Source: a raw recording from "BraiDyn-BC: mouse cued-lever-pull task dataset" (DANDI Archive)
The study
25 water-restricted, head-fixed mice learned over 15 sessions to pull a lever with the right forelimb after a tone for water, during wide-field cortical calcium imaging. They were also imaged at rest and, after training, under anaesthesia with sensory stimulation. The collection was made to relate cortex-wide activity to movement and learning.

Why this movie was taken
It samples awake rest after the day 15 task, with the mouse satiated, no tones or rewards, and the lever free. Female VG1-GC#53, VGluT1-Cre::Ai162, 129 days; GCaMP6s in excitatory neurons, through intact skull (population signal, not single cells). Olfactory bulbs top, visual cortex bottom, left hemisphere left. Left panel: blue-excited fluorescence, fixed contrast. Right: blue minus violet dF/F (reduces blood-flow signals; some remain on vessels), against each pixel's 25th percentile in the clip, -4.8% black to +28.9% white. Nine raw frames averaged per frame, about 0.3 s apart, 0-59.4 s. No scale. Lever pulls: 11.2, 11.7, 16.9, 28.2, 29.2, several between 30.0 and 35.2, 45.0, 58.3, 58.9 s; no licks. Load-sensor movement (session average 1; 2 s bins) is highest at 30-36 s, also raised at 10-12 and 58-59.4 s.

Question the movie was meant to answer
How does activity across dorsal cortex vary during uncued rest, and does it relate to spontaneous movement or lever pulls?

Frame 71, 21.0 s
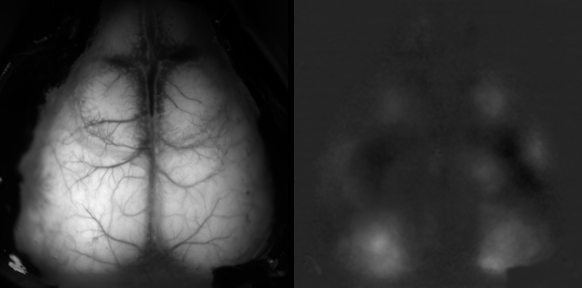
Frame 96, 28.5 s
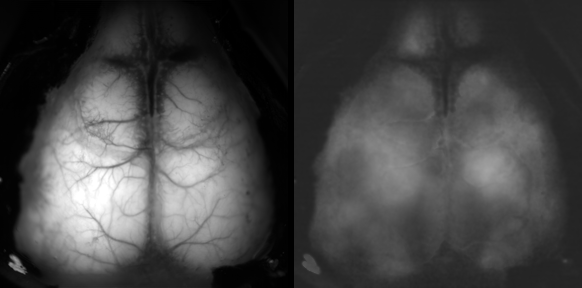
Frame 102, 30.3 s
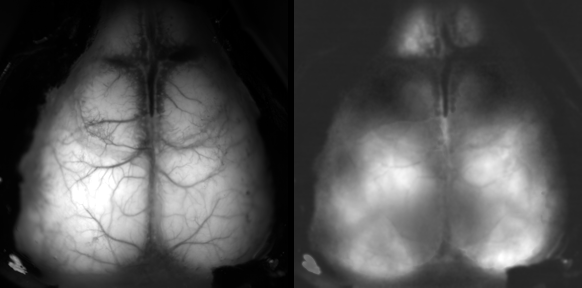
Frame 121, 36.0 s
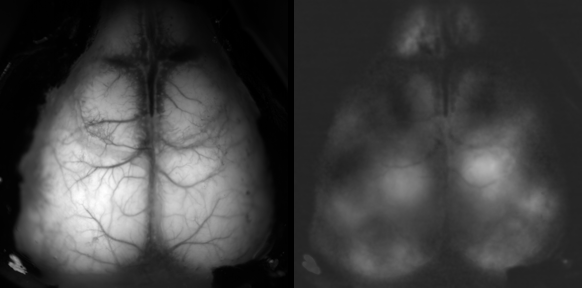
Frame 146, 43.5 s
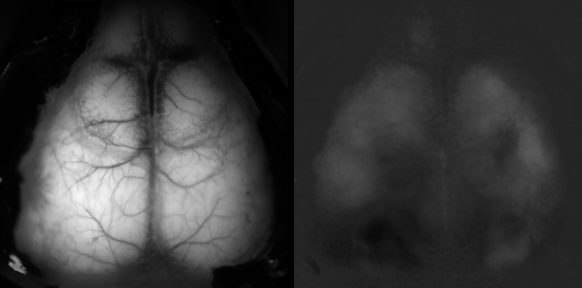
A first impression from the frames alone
Left visual cortex outweighs the right around three separate right-forelimb pulls. Seen: at 16.8 s left visual cortex is raised while the right is deeply low. At 45.0 s the left is the most active region, with only a weaker lateral patch on the right. The earlier notes put left visual dominance at 58.2 s. All three moments lie within about 0.1 s of a pull time. The notes treat the changing visual side as unrelated to pulling because the left also leads at 0.9 s without a pull, but they did not pool the three pulls. Established: each visual cortex mainly serves the opposite visual field, so the left hemisphere would see the right paw and lever. Inference: sight of the paw, a rightward gaze shift or a lateralised movement signal could bias visual cortex at isolated pulls. Against it: the bias is not evident at 28.5 s, reverses at 30.3 s and is absent from the broad 11.4 s response. With so few pulls this may be chance.

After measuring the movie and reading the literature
One-sided visual cortex bursts near some pulls
In one minute from one resting mouse, left visual cortex was clearly more active than right at three of five isolated lever pulls, but similar one-sided events occur without pulls and the link did not repeat in any of four other clips, so a connection with pulling is not established.

First, what cannot be settled: no eye trace or full session was available, so the cause of these events is untested, and the repeat test came out against a link with pulling.

The observation is right. With boxes mirrored about the midline, left visual cortex exceeded right by 7.3, 10.5 and 7.0% dF/F at the pulls at 16.9, 45.0 and 58.3 s, 3 of 5 isolated pulls; the other two were weakly positive. Sliding the five onsets around the clip never matched this (p=0.005), and it survives dropping any one pull. Blue-only fluorescence agrees and the frames do not move, so it is a neural asymmetry. The clip is one minute of one mouse, chosen moments were looked at first, and luck of the excerpt remains possible.

Evidence against a link: the bias reverses in the long bout at 30 s. The clip has five left-leading and five right-leading events, and two left-leading ones have no pull. Compared with visual events of similar size, those near pulls lean left only as a trend (p=0.07). In four other clips 24 pull onsets average z -0.11 (p=0.72), although a planted effect of full size was found in each of three clips tested; half size was missed in one. All six clips hold one-sided events, 30 left and 38 right, including one without pulls.

Evidence the other way: all five isolated pulls are positive; one form of the index stays at p 0.010 to 0.030 over all 14 pulls; limb, parietal and retrosplenial boxes also lean left; and five later uncued pulls of this mouse trend left (p=0.06). Only four comparison pulls come from rest, so a link restricted to this mouse's spontaneous pulls is not excluded.

Seeing the paw is a poor cause, because imaging was done in darkness and the bias was present about 0.1 to 0.4 s before the recorded pull in two of three cases. A forelimb motor signal is unlikely: M2 and lateral motor cortex show no left lead, though limb cortex does slightly.

The best account, an inference, is mostly bilateral activity with one-sided excursions, some of which fell on pulls by chance. The nearest paper opened, PMC6510533, already separates bilateral from unilateral ongoing activity and finds monocular V1 less bilateral. Saccades are a possible driver: V1 neurons respond to saccade direction with the retina silenced (PMC9534749). The passages of the source paper that were read report no such left-right comparison. Little is left as new beyond an unproven coincidence.

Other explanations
1. Saccade or orienting signal accompanying some spontaneous pulls: about 25%, untested. For: V1 has direction-selective saccade responses with the retina silenced by TTX, and activity can precede the saccade (PMC9534749); the asymmetry precedes the pull in 2 of 3; frontal cortex rises in the same frame in 2 of 3 cases (at 57.9 s it does not). Against: not measured; single neurons in that paper, not a hemisphere-wide bias; its head-fixed saccades number about 3/min against 10 one-sided peaks in this minute.
2. Sight of the right paw or lever: about 3%. Against: imaging in darkness; bias before the recorded pull in 2 of 3. For: left hemisphere serves the right field (established); a paw moving before the lever is detected, or stray light, cannot be excluded.
3. Lateralised right-forelimb motor signal: about 6%. For: limb/trunk also leads left, p=0.010, small. Against: M2 and lateral motor show none; cued task pulls, 6 onsets, z -0.25.
4. Blood flow, movement or display: about 1%. Against: blue-only agrees (r=0.97), shift at most 0.05 px, no duplicates, V1 boxes practically unsaturated.

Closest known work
Nearest: PMC6510533 (opened by passages): ongoing widefield activity in awake mice is largely bilateral, split into (L+R)/2 and (L-R)/2, and monocular V1 is less bilateral than expected. Same: one-sided visual fluctuations without a stimulus. Differs: visual task, no lever pulls. Left as new: only the unproven coincidence with 3 of 5 pulls.
PMC9534749 (opened by passages): direction-selective non-visual saccade responses in V1. Differs: electrophysiology in one hemisphere, no pulls.
PMC9671502 (opened by passages): self-initiated right-paw pulls in widefield imaging; visual cortex decodes pulls latest. Differs: bilateral decoding; no visual asymmetry in the passages read.
PMC10506534 (not opened; abstract only): saccade-responsive neurons across mouse visual cortex.

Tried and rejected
Tried five V1 boxes, three indices, several windows and lags, blue-only signal, other areas, leave-one-out, equal-size events without pulls, cued against uncued pulls. In the main clip a window reaching only backwards weakens the effect (p=0.025), and in the same-mouse task it gives a right-leading trend (p=0.04); neither is claimed, being one of several windows.
Processing: the L-R difference is not made by blood-flow subtraction (blue-only agrees) or frame movement. Averaging nine raw frames limits timing to 0.3 s. The 25th-percentile baseline is per clip, which fixes where zero lies for each side but not the coincidence in time. In frame 57, 26% of the right box is clipped at black, so 16.9 s is underestimated. Excerpting one minute could well have produced the coincidence by luck. Mirrored edge crescents in the difference maps come from imperfect hemisphere alignment; small central boxes agree.

